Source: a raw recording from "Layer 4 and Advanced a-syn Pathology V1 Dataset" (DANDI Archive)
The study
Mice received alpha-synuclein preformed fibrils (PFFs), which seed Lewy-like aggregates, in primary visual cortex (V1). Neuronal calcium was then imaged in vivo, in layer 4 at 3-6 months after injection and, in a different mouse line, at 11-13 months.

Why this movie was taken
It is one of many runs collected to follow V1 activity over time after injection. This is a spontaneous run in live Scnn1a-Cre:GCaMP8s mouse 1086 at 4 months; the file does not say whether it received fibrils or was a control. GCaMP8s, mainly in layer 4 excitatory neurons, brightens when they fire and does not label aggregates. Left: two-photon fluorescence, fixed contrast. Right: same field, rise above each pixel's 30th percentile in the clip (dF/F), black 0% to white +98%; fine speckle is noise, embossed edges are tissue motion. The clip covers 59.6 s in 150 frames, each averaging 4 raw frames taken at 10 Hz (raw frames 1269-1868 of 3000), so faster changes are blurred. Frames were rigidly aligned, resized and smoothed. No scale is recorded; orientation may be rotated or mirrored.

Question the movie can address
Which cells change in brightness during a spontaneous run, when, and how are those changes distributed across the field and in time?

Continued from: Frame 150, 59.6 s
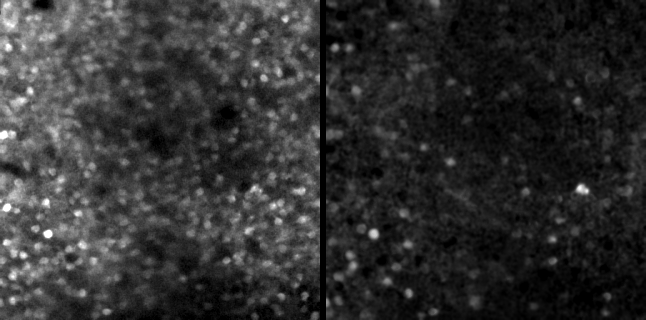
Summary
Layer 4 excitatory neurons in V1 normally receive thalamic input, excite one another and are restrained by local inhibitory cells. Their spikes let calcium in, which brightens GCaMP8s; clearance makes the signal outlast firing, though in mouse V1 this sensor typically halves within about 0.15 s after drive ends (PMC10060165). In this spontaneous run, activity was sparse and kept changing hands. Neurons fired in probable short bursts at 0–6 s. A touching pair brightened at about 8 s and stayed raised to about 14 s, too long for a single burst. The clearest local event came at 20.0–22.0 s, when about five lower-field sites, including the same touching pair, rose in a staggered order, then separated. Looser groups followed right of centre (33.6–34.8 s), toward one side (42–44 s), in the lower field (52–58 s) and opposite it (56–59.6 s). Shared input or local excitation could link their members, but chance is possible. Brightness also rose and fell across the whole field together, by up to about 20%. In-plane tissue motion does not account for these lifts. Coherent neuropil activity, known over at least 200 µm in V1 (PMC5519560), a small depth change or uncorrected brightness could, so their origin is open.

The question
The movie answers this partly. Scattered individual neurons change in brightness throughout; at any moment roughly 5% of the visible cell bodies stand clearly above their surroundings. Some rise within 0.4 s and fade over seconds; others stay raised for several seconds. The strongest are spread widely, including the lower field, the margins and right of centre. Few appear in the dim upper centre, largely because few bodies are visible there; those that are visible are active nearly as often as the rest. The number of cells active together varies only slightly more than chance and is highest at 34.4–35.6 s, during a field-wide lift. Beyond touching cells, near neighbours are on average no more correlated than distant ones, so the local groups are suggestive rather than established. No convincing whole-field burst of cell bodies occurs. The 400 ms averages, motion and signal spill leave firing order, weak events and true synchrony unresolved. Unknown treatment prevents any conclusion about alpha-synuclein.

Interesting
1. Some of the same cells are active again about 28 s apart. Two neighbours near the upper corner and a central cell stand out around both 32.0 and 59.2 s, with a lower-margin neuron and a few others; seven cells overlap where about one or two would be expected by chance. The strongest cell in the upper field on the opposite side is a different one each time. This could be a recurring ensemble. Confidence is low, because this pair of moments was picked after the fact, some of these cells fire often, and a returning tissue depth could reveal the same cells. Test by correlating motion-corrected traces over the full run against time-shifted controls.

2. The touching pair stayed raised together for about six seconds, then lit together again at 21–25 s, the second time almost without the small third cell. Shared input or mutual excitation could link the two; spill between touching bodies could also make them look linked. Prolonged elevation and the repeat are fairly certain; the cause is not. Test with faster, higher-resolution imaging and targeted electrical recording.

3. Many neurons are bright in every frame yet rarely rise in dF/F: about a third of the forty brightest resting cells. They could express more sensor, hold high resting calcium or fire tonically, which a percentile baseline would hide. The pattern is fairly certain, the meaning uncertain. Test with a calcium-independent reference label or lifetime imaging, comparing fibril-injected and control mice.

